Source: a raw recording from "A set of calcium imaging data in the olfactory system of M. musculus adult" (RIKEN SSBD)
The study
In vivo two-photon GCaMP imaging of the adult mouse olfactory system (sensory neuron cell bodies, their axon terminals in glomeruli, and mitral/tufted cells), comparing activity during nasal airflow and during odors at several dilutions.

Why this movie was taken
It is one recording of many, not chosen for what it shows. A living, tracheotomized mouse gets valeraldehyde 1:100 (inferred from the file label) for 12 s under artificial sniffing, one cycle per 0.6 s (inferred). Onset near 55 s is inferred from other trials of the series; no stimulus or breathing trace exists. GCaMP3 (brighter when calcium rises) is in mitral/tufted cells, probably their dendrites in glomeruli (inferred). Both panels show the same 346 x 24 µm strip, 0.66 µm per pixel. Top: gray fluorescence, lightly smoothed. Bottom: dF/F against the 48-53 s mean, 4 µm blur: black no change, red +30%, yellow +80%, white +150% or more, blue -25%, cyan -50%. 293 frames, 0.096 s apart, each the mean of 3 scans, cover 48.0-75.9 s of an 81 s recording. Motion and bleaching are uncorrected; detector offset is not subtracted. No clock or scale bar is printed.

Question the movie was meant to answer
Does mitral/tufted calcium signal change around the odor period or with the sniff cycle, and if so where and when?

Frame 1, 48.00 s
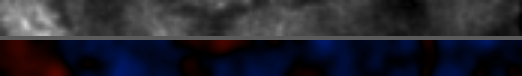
Mitral and tufted cells are the output neurons of the olfactory bulb. Each normally sends its apical dendrite into one glomerulus, where axons of sensory neurons sharing a single odorant receptor release glutamate onto it. Periglomerular and short-axon cells shape that drive with inhibition, and granule cells inhibit the lateral dendrites deeper down. Depolarization and spikes let calcium into the dendrites, and GCaMP3 reports this with a lag of tenths of a second, so it smooths individual spikes but could still follow a 0.6 s sniff. Because the mouse breathes through a tracheotomy, the artificial sniff sets nasal airflow. Airflow alone can drive the bulb, since many sensory neurons also respond to mechanical stimulation. The experiment asks what valeraldehyde, an aliphatic aldehyde, adds to that rhythm.

The tissue is now in its presumed pre-odor state, about 7 s before the inferred onset. Resting GCaMP3 fluorescence is uneven: a bright patch some 40 µm wide at one end is probably part of a glomerular tuft, and dimmer neuropil with darker gaps fills the rest. That patch sits slightly above its own baseline mean while most other neuropil sits slightly below. This could be one phase of sniff-driven activity, but noise or small brain movement would look the same in a single frame.

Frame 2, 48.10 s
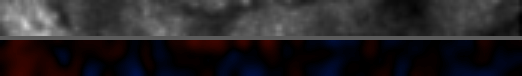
The mitral/tufted dendrites stay in their resting, presumed pre-odor state, with no clear calcium event over this tenth of a second. Much of the neuropil that sat slightly below its baseline mean has returned to about that mean or just above it, in small patches that do not follow any obvious glomerular outline. GCaMP3 can begin to rise this fast, so a weak shared depolarization at one phase of the sniff is possible. Scan noise or slight brain movement in depth could produce the same small shift, and only a repeat every 0.6 s, about six frames, would favour airflow.

The bright, probable tuft remains slightly above its mean in both frames, which makes single-frame noise a less likely explanation there. Slightly higher resting calcium, slow drift or a small displacement of this bright tissue could each keep it raised.

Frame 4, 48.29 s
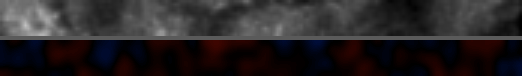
The mitral/tufted dendrites show no large calcium event, but the weak rise shared by much of the tissue persists. Averaged over the neuropil outside the bright, probable tuft, fluorescence went from about 3% below its baseline mean at 48.00 s to 1-2% above by 48.19 s, and it is still there now, although small patches look mixed. A step of 4-5% is several times the frame-to-frame noise of so large an area, about 1%, so photon noise alone is an unlikely cause. A weak shared depolarization during one phase of the sniff, or slight brain movement in depth, remains possible.

The tuft ran ahead of this. It stayed 3-5% above its mean for the first three frames, then fell to about 1% below, which argues against steady high resting calcium or slow drift. Because zero here is a mean over many sniffs and not a resting floor, dipping below it does not require calcium to clear unusually fast. The tuft could therefore be leaving an earlier phase of the same 0.6 s cycle, though one partial cycle cannot show that.

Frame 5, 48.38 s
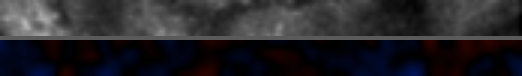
The mitral/tufted dendrites remain near rest, and the weak shared rise is now ending. Most of the neuropil has slipped from 1-2% above its baseline mean to about 0-2% below, and the bright, probable tuft, which fell earlier, is 2-3% below. Tissue near the opposite end is still slightly above, so the regions are not moving exactly together. The most noticeable drop is in and beside the dim gap next to that raised tissue. Few photons come from such sparsely labelled tissue, so noise there makes a larger fractional change, and the drop need not mean that calcium fell in dendrites.

Across the strip, the neuropil has gone from low at 48.00 s to weakly raised at 48.19-48.29 s, and now lower again. Averaged over this much tissue the swing exceeds photon noise. Its order and duration fit part of a 0.6 s sniff cycle, but brain movement could also give them. If airflow drives it, the shared rise should return near 48.7-48.8 s.

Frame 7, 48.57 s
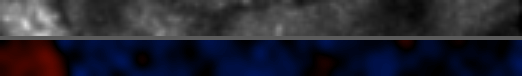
The mitral/tufted dendrites in the bright, probable tuft now show the first convincing candidate for a calcium event. The tuft was near its baseline mean at 48.48 s, and one frame later nearly all of it in view is raised, by about 7% on average and up to about 11%, while most other neuropil sits 3-5% below its mean. The rise stops at the tuft's edge, and the bright spots inside brighten without clearly moving. This argues against scattered noise, a field-wide brightness change or sideways displacement, although movement in depth remains possible.

Dendrites sharing one glomerulus receive input from the same sensory axons, so a synchronous burst of glutamate would probably raise calcium across the whole tuft. Before the presumed odor, airflow is a likely drive, though spontaneous activity could also do this.

The weak elevation of the tuft at 48.00-48.19 s may have been the previous sniff's response, about half a second earlier. Another rise near 49.2 s would support this.

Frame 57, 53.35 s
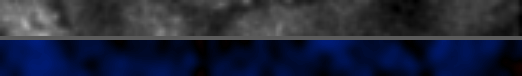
The mitral/tufted dendrites are still in their presumed pre-odor state, but the neuropil and the area at the opposite end now clearly follow the sniff. The shared rise returned near 48.8 s as expected, and since then both have swung by about 5% from trough to peak, peaking every 0.60 s. The rise at 52.97-53.06 s is one such peak, and 53.35 s is a trough. Because the mouse breathes through its tracheotomy, a rhythm at exactly the artificial sniff rate points to nasal airflow. In other work, artificial sniffing of this kind drove sensory axons in about half of glomeruli (PMC13116878). Sideways movement does not follow the cycle, though small movement in depth is not excluded.

The probable tuft follows the sniff less regularly. It rose again near 49.3, 50.0, 50.6 and 52.3 s, hardly at all near 51.1 s, and most strongly at 51.73-51.82 s, to about 13%, its largest event so far. Irregular spontaneous input probably adds to the airflow drive there. Since about 52.5 s it has stayed below its mean, ending 7-10% low, through less of that input, bleaching or slow focus drift.

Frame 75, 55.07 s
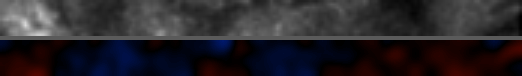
The mitral/tufted dendrites in the bright, probable tuft may be starting a calcium response as the inferred odor onset arrives. The tuft stays 4-12% below its baseline mean through 54.98 s, then within one frame rises to about 3% above. Its bright spots brighten roughly in place, so sideways displacement is unlikely, though movement in depth is not excluded. Rapid recovery of the tuft also argues against bleaching alone as the cause of its earlier low level.

The neuropil has kept its weak airflow rhythm, peaking near 53.6, 54.3 and 54.8 s, and it is now falling on schedule to about 2-3% below its mean. The area at the opposite end shared that timing in every recent cycle, yet it is now 1-3% above its mean. It has therefore broken from the shared rhythm just as the tuft rises, which airflow alone explains poorly and which could be the first arrival of valeraldehyde.

The tuft's step is no larger than its earlier spontaneous or airflow-driven rises, so a sustained climb is needed to favour odor.

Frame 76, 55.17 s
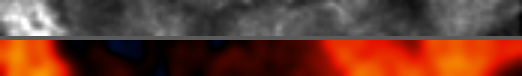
The mitral/tufted dendrites now fire a strong, spatially selective calcium response, most likely to valeraldehyde. Within one frame the bright, probable tuft and a stretch of about 130 µm at the opposite end both rise to roughly 40-60% above baseline, several times the 48.57 s event. These are the two areas that were weakly raised at 55.07 s, so that step now looks like the leading edge of this response. So steep a GCaMP3 rise suggests a synchronous burst of sensory input and dendritic spiking.

The roughly 175 µm of neuropil between them stays near baseline or only weakly raised, and bright structures brighten in place, which makes brain movement an unlikely cause. Probably only glomeruli whose receptors bind the aldehyde are driven. The larger area contains two stronger parts separated by a less raised, dim gap, so it may hold more than one glomerulus. Odor timing is inferred, so persistence over later sniffs would strengthen this reading.

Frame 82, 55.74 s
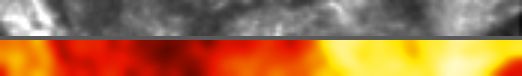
The mitral/tufted response now spreads across the whole strip, but its regions follow different time courses. The probable tuft peaks near 80% above baseline around 55.36 s and falls to roughly 40% by 55.64 s. The large area at the opposite end averages about 110% by 55.45 s and eases only to about 90%. The neuropil between them follows the tuft by about 0.1 s, peaks at roughly 40-50% near 55.45 s, then declines to 20-40%. My earlier suggestion that only the end areas were driven is therefore too narrow.

The lag and smaller size fit glomeruli with weaker or later sensory input, though lateral dendrites or out-of-focus light from active neighbours could contribute. The early declines probably reflect fading input within the sniff, perhaps helped by periglomerular inhibition, while the large area may receive longer drive.

A second burst is now beginning. In one frame the whole tuft climbs by about 14 points, to 57%, and the large area by about 12, while the neuropil between keeps falling. That is far above flicker and comes about one sniff after 55.07 s, so airflow probably paces the odor response.

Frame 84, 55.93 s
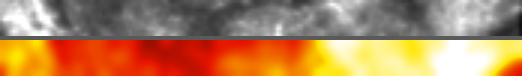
The mitral/tufted dendrites answer a second sniff, adding calcium to what remains from the first. The probable tuft peaks at about 70% at 55.83 s, then eases slightly. The intervening neuropil stays nearly flat until 55.93 s, when it rises modestly in most places. As in the first response the tuft leads and the neuropil follows, and the renewed climb started close to one inferred sniff after the first, which supports sniff-locked drive.

The large area keeps climbing, to about 140% on average in its outer part, where the strongest spots pass 150% and saturate the scale. Calcium and GCaMP3 there probably cannot clear before the next burst, so the responses sum. The tuft does not exceed its first peak, perhaps through weaker drive or stronger periglomerular inhibition. The dim gap within the large area rises less than its outer part but at the same time, so reduced labelling explains it as well as a border between two glomeruli. A third cycle near 56.3-56.4 s would test this rhythm.

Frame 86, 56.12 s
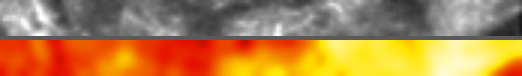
The second sniff's response is now fading in the most strongly driven mitral/tufted dendrites while still building in the neuropil between them. The probable tuft falls from about 70% to 40% above baseline within 0.2-0.3 s, and by 56.12 s the large area also drops, its outermost part leaving saturation. Meanwhile the intervening neuropil keeps climbing to about 50% on average, with some patches at 70-80%, slightly above its first peak. These opposite changes argue against a field-wide brightness shift.

The tuft peaked near 55.83 s, so the neuropil now trails it by almost 0.3 s, compared with about 0.1 s in the first sniff. Slower or more prolonged sensory input, summing over two sniffs, probably explains the late rise. Simple light spill from active neighbours fits less well, because they are declining. The large area's fall shows that its calcium signal can partly recover between bursts, though it remains near or above 90-100% in most places.

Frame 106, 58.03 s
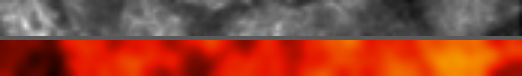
The mitral/tufted dendrites have settled into a smaller, sniff-paced rhythm. The probable tuft has burst again near 56.4 and 57.1 s, and climbs from about 12% to 50% between 57.46 and 57.65 s before falling back by 58.03 s. Peaks every 0.6 s since 55.83 s strongly support airflow-paced drive. The large area peaks with the tuft or up to a frame later, at about 80% on average, but falls only to about 50% between bursts, so calcium from successive sniffs still overlaps there.

The intervening neuropil dips to about 20% as the tuft peaks and is highest, at about 30%, nearly 0.3 s later as the tuft falls. I earlier stressed slow summation, but this timing fits later input in each sniff better. The neuropil also peaked late, within about 0.1 s of this phase, when only airflow was presumed to drive it. Odor has probably enlarged that late response, whereas the large area has moved from the same late phase to one near the tuft's. This argues against shared movement or light spill.

All regions respond less than during the first two sniffs. Sensory neuron adaptation, presynaptic inhibition or synaptic depression could explain this; bleaching seems too slow to be the main cause.

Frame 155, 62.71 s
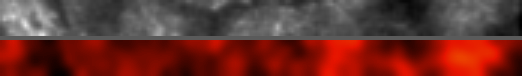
The mitral/tufted dendrites, still inside the presumed odor period, have shifted from a sustained response to mostly brief bursts, one per sniff. In the latest cycle the probable tuft climbs from about 3% at 62.24 s to 35% at 62.43 s, and to 45-55% in its outer, more responsive half, then falls by 62.71 s. Trough to peak this burst is about 32 points, slightly below the 37 points at 57.65 s. The large area's burst has shrunk somewhat more, from about 34 to 25 points, but its main loss lies between bursts, where it now drops to about 14% instead of 48%. Calcium carried over between sniffs has mostly cleared there.

The intervening neuropil now ranges only from about 7% to 15%, and still peaks about 0.25 s after the tuft, so its late timing persists.

Such uneven decline argues against bleaching alone. Sensory adaptation, presynaptic inhibition or synaptic depression probably trims the prolonged input, while airflow still times each burst. Airflow alone gave swings of only about 5% in the large area before the presumed odor, so it can supply just a small part of these bursts.

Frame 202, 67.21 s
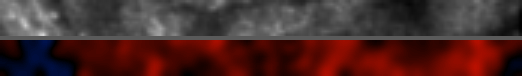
The mitral/tufted dendrites kept answering each sniff until about now, then the probable tuft misses a burst, most likely because valeraldehyde is ending. The cycle peaking at 66.63-66.73 s, the twentieth burst since 55.36 s, still comes on time. The tuft rises from about baseline to 26%, and the large area from about 9% to 29%, with their strongest parts near 42-45%. Both bursts are about a fifth smaller than near 62.4 s, so the two regions have declined together.

The neuropil between them again starts low and peaks near 66.92 s, at roughly 20%, slightly above its recent peaks. Its delayed phase survives, and its response is not simply fading.

The next rise should be under way by 67.21 s, yet the tuft continues down to about 2% below baseline, while the large area manages only a weak rise, from about 6% to 14%. Twenty sniffs of 0.6 s make 12 s, the inferred length of delivery, so withdrawn receptor drive is likely, and the weak burst in the large area may come from remaining odor or airflow. The tuft's undershoot could reflect lingering inhibition, but focus drift could contribute.

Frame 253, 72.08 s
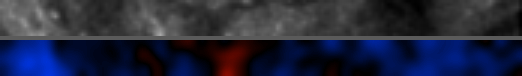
The mitral/tufted dendrites have lost their odor bursts, but the large area still follows the sniff. After the weak burst at 67.21 s it fell below baseline by about 67.6 s. Since then it has averaged about 7% below its baseline mean while swinging by about 6% every 0.6 s, as in the present rise from about 10% to 4% below by 72.17 s. The artificial sniff is therefore still running, and airflow alone now gives only a small fraction of the earlier bursts, so valeraldehyde was probably their main drive. The large area has also moved back from the odor-period timing toward its late pre-odor phase.

The probable tuft fell to about 17% below its mean, and more than 20% in its inner half, and is still about 16% low. Its own airflow rhythm has almost vanished, which suggests reduced activity and not only dimming. Lingering inhibition or adapted sensory neurons could do this. However, the undershoot is deepest in the tuft, although the large area responded more strongly. A thin bright process has also appeared in the intervening neuropil and a nearby patch stays about 10% raised. Some movement in depth, perhaps through odor-evoked changes in blood volume, may therefore add to the loss.

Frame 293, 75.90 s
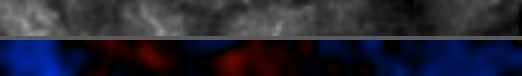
The mitral/tufted dendrites remain without odor bursts, while airflow continues to pace a weak rhythm. The neuropil between the formerly responsive areas rises from about 3% below its baseline mean near 75.6 s to 2-3% above at 75.80-75.90 s, with patches near 10%. This is one of a series of small peaks repeated every 0.6 s, and it falls at the phase this neuropil followed before the presumed odor. The large area swings in near step by about 6%, so both have returned to a shared late phase. The patch noted at 72.08 s falls to near baseline before joining this rise, so a lasting tissue shift does not explain it alone.

The probable tuft is about 13% low, partly recovered from 17% two to seven seconds after odor bursts ended, and the large area about 7% low. The tuft's weak sniff rhythm is also beginning to reappear. Uncorrected bleaching would not recover, so it is not the main cause. Nearly 9 s is long for fast synaptic inhibition; sensory adaptation or reduced resting activity could last this long, but the tissue pattern is also returning toward its pre-odor appearance, so relaxing movement in depth remains an alternative.

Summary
Mitral and tufted cells carry the bulb's output, and their dendritic calcium reports sensory drive as shaped by local inhibition. Before the presumed odor, the neuropil and the large area at one end swung by about 5% with each 0.6 s sniff, while the probable tuft rose less regularly, most strongly by about 13% at 51.73-51.82 s. From 55.07-55.17 s the tuft and the large area responded steeply, most likely to valeraldehyde. The tuft reached almost 80% near 55.36 s, and the large area passed 150% in places by 55.93 s as two bursts summed. The neuropil between them responded more weakly, trailing the tuft by about 0.1 s in the first sniff and 0.25-0.3 s afterwards. By 62 s the large area cleared most of its calcium between bursts. The tuft gave twenty bursts, the last at 66.63 s, and missed the next. The large area gave a weak twenty-first at 67.21 s, and the kymograph, sampling its inner edge, shows activity until about 67.5 s. Both areas later sat below baseline, while the weak airflow rhythm continued.

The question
The movie answers yes for both parts. Calcium rises at 55.07-55.17 s, lasts about 12 s, and ends near 67.2-68 s, strongest in the large area and the tuft (55.74 s against 48.00 and 75.90 s). During the response, bursts follow a 0.6 s cycle in every region. Before and after it, a weak rhythm of the same period appears in the neuropil and the large area, roughly 3-6% from trough to peak, and less clearly in the tuft. It matches the artificial sniff, is not carried by sideways movement, and nearly vanishes from the tuft at 68-72 s while continuing elsewhere, so it is not a uniform brightness change. Three other recordings of this field with the same label show the same response, rhythm and ending. Odor and sniff timing remain inferred, and without a blank trial valeraldehyde is likely but not proven as the cause.

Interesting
First, sniff timing depends on region and odor. The neuropil peaks late with and without odor, whereas the large area shares that late phase in presumed clean air, moves about 0.1 s earlier during odor, and returns toward it afterwards, as also happens in the repeats. Odor may add early receptor drive to a late airflow response. Tufted and mitral cells are also known to lock differently to sniffing without odor (PMC7378796). I am confident of the timing, not the cause. A recorded sniff trace, sensory-axon imaging at the same site and local GABA receptor block would separate these.

Second, adaptation mainly removes the signal carried over between sniffs. From 57.65 to 66.73 s the large area's trough falls from about 48% to 9%, while bursts measured from trough to peak shrink by about 30% in the tuft and 40% in the large area. Habituation of glomerular responses after 30 s of odor was traced mostly to sensory neurons (PMC4585128), and presynaptic inhibition could add to it here. I am fairly confident of the pattern, though indicator nonlinearity affects amplitudes. Comparing sensory-axon calcium with and without GABA-B block, across dilutions, would test presynaptic control.

Third, the tuft falls to about 17% below baseline after the odor and recovers to about 13% by the end, with the large area about 7% low. The repeats show an undershoot too, and recovery argues against bleaching as the main cause. Because tissue texture also changes after odor in all four recordings, reproducible movement in depth, perhaps from blood-volume changes, competes with lasting suppression. In this trial the tuft was already about 8% low just before odor, so confidence is moderate to low. A calcium-insensitive marker and blank trials would decide.

